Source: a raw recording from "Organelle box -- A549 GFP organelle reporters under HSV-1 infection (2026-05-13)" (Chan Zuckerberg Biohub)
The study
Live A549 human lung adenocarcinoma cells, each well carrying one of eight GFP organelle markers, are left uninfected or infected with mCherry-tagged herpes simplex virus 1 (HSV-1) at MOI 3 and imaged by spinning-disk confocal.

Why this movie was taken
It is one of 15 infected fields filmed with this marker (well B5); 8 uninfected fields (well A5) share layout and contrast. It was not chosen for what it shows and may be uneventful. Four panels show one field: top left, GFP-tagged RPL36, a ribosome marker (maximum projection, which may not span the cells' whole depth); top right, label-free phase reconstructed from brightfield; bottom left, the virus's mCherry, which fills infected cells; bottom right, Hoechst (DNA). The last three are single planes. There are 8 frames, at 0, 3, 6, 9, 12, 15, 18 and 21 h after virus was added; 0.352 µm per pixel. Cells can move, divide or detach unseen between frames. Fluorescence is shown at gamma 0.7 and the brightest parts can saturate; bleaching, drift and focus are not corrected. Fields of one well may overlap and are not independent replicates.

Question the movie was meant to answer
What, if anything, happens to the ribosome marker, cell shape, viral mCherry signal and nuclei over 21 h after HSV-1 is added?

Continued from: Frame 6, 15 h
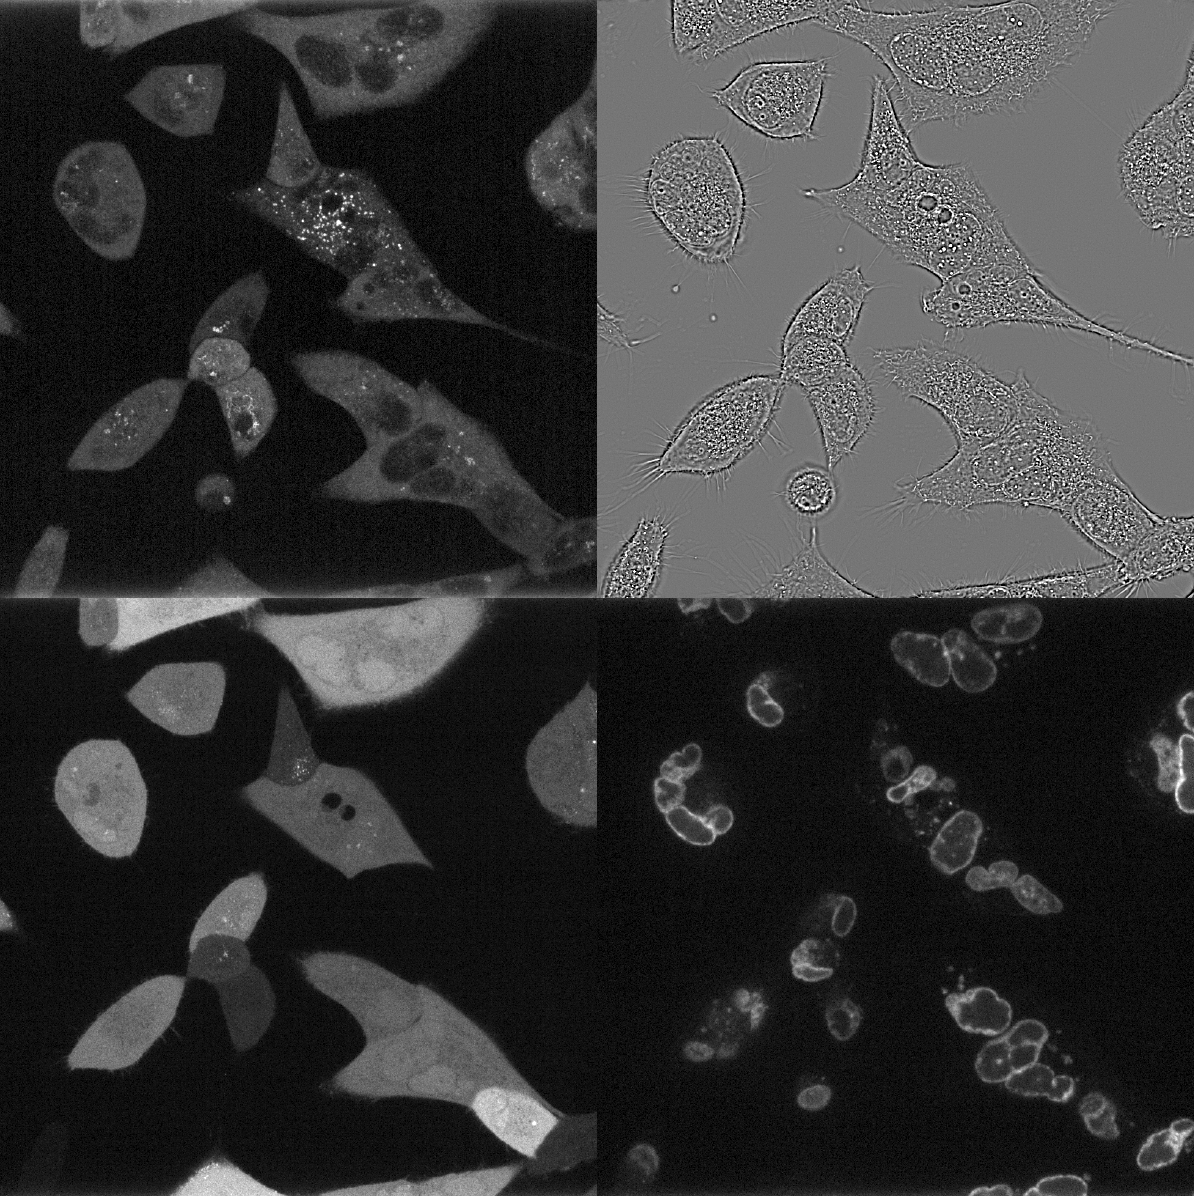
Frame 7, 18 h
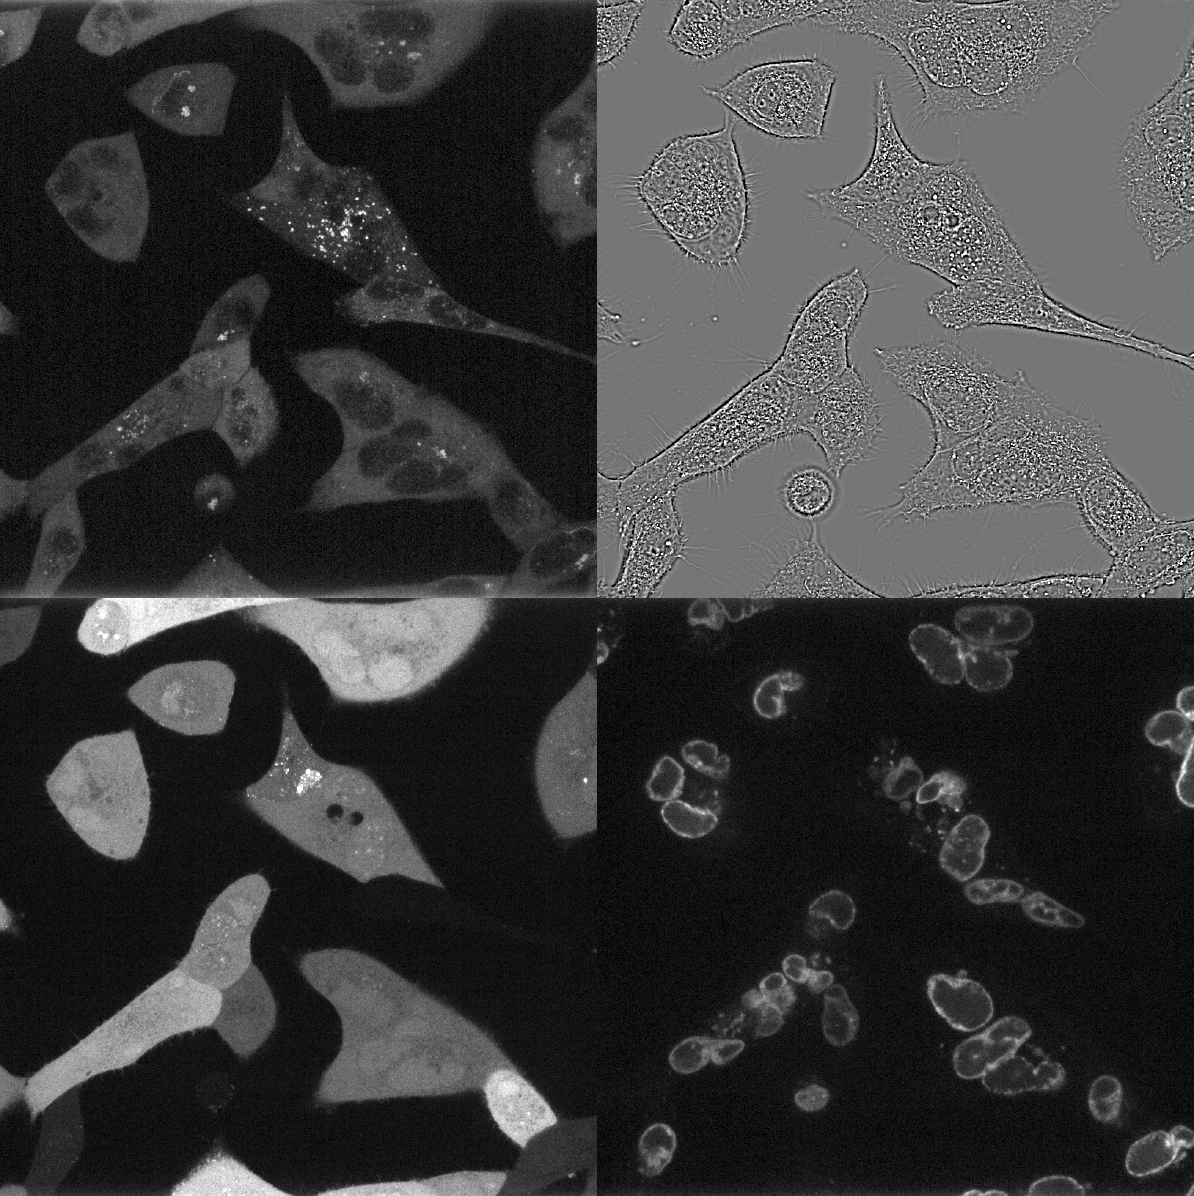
Late cells are catching up in viral expression without merging. In the central cluster, the small middle cell has more than tripled its mCherry since 15 h and come close to its upper neighbour, so the step between them has almost gone. Their RPL36 still differs about fourfold across a sharp boundary, so their cytoplasms have not mixed. The two large lower cells also lack a clear mCherry border, but similar brightness alone does not show fusion.

The upper narrow cell has brightened, yet a thin boundary with the puncta-rich cell remains. Its dense mCherry cluster now lies inside the Hoechst-rimmed, RPL36-poor nucleus, so it is probably viral protein gathered in a replication or assembly compartment, or aggregating there, rather than lysosomes or Golgi. Finer mCherry specks also lie in its cytoplasm.

Other infected nuclei keep Hoechst-rimmed, RPL36-poor interiors, while cytoplasmic RPL36 persists. The lower-left member of the cluster has stretched out to contact its neighbours, the left oval cell has elongated toward the cell above, and cells remain attached, so neither motility nor adhesion has collapsed. The small round cell and the long-tailed cell are barely above background in mCherry, so expression is still uneven.

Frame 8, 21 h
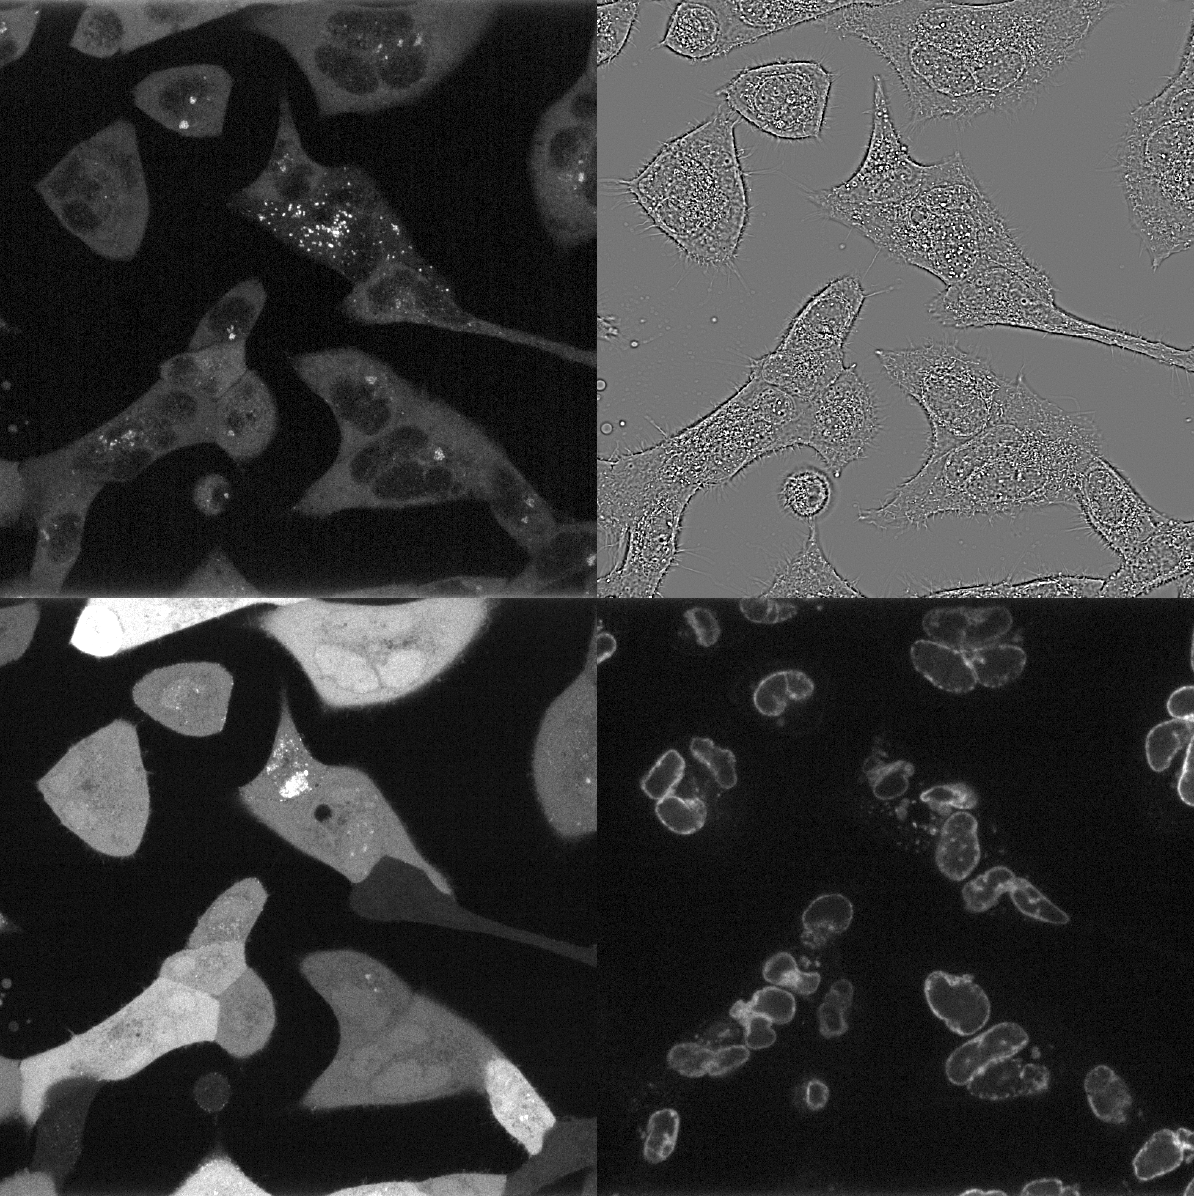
The last hold-outs are now expressing virus. The long-tailed spindle cell below the puncta-rich cell has gained weak, even mCherry and its chromatin looks more rim-like, while the small round cell has also brightened slightly and its DNA has become a small ring. Delayed entry, slow gene expression or second-round spread from neighbours could explain the lag.

In the central cluster the small middle cell has overtaken its upper neighbour in mCherry, so the step between them is back with its direction reversed: the similar levels at 18 h were two separate cells crossing. A thin line is visible between the two large lower cells, whose mCherry has levelled off without meeting, so they too are probably separate. The upper narrow and puncta-rich cells now match in mCherry, but their RPL36 still differs and their granules remain segregated, which argues against mixing. The narrow cell's mCherry cluster has grown to fill most of its nuclear interior.

RPL36 stays cytoplasmic, and infected nuclei keep RPL36-poor interiors with rim chromatin; many of the remaining bright RPL36 spots lie beside or between nuclei rather than within them. Followed cells remain attached, so by 21 h infection has reorganised nuclei without obvious widespread lysis. Two uninfected fields end nearly confluent with compact nucleoli and textured chromatin, so imaging alone does not produce this state.

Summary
HSV-1 brings no ribosomes, so it must use those of the A549 cells, which build pre-60S particles in nucleoli and send them to the cytoplasm. At 0 h RPL36 marks both ends of this route. By 6 h the cells have contracted, many nucleoli look granular, and one narrow cell shows the first faint mCherry. mCherry fills several cells from 9 h, most by 12 h and nearly all by 21 h. From 9 to 15 h many nuclei change from textured chromatin to Hoechst-bright rims around dark interiors and lose most nucleolar RPL36. Replication compartments pushing chromatin aside and disrupting nucleoli would explain this, though no marker identifies them here. Some cells probably fuse between 6 and 12 h, while many touching neighbours stay separate. Several cells respread by 15 h. Cytoplasmic RPL36 persists but falls by about 37%, against 2–10% in two uninfected fields, so bleaching alone does not explain it; ribosome loss or changed cell thickness could. In other work, infection with an HSV-1 strain lowers ribosomal subunit supply and draws ribosomal proteins into nuclear aggregates [PMC12204162]. Followed cells stay attached, without widespread lysis.

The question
RPL36 leaves most nucleoli but stays cytoplasmic: its median nuclear peak falls from about 3 to 1.9 times the cytoplasm, while uninfected cells keep compact nucleoli. In the long-tailed cell this loss precedes visible mCherry (15 h). mCherry rises unevenly, first faintly at 6 h, with the last cells still weak at 21 h. Nuclei gain rim chromatin, clearest at 12–21 h. Cells contract by 6 h and cover falls from 67% to about 40% of the field, whereas two uninfected fields from one well grow to near confluence and divide. Three infected fields of the same well repeat the contraction and the mCherry rise, so infection is the likely cause. Focus and field exit still limit single-cell claims, and translation is not measured.

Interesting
1. The upper narrow cell builds a dense mCherry cluster inside its Hoechst-rimmed, RPL36-poor nucleus, from specks at 15 h to most of the interior by 21 h. Its nuclear position is fairly clear; whether it is an assembly site, replication compartment or protein aggregate is a guess. Staining for capsids, ICP8 and nuclear chaperones, or electron microscopy, would test this.

2. In two bodies at 9 h, nuclei that were in separate cells at 6 h share one mCherry-filled cytoplasm but differ in chromatin and nucleoli, as if an early infection had merged with a later one. Other contacts keep steps in mCherry or RPL36 to 21 h, so fusion seems selective. Confidence is moderate, because grouped nuclei also occur in uninfected cells. Cytoplasmic dyes, membrane labelling and glycoprotein B-null virus would distinguish these.

3. Cells contracted at 6 h, before most showed mCherry, and some respread while viral expression rose. Uninfected fields spread instead, so infection probably causes the contraction. Incoming virion proteins or early viral genes may act first, with adhesions rebuilt later. UV-inactivated virus, with paxillin and actin imaging at shorter intervals, would help.

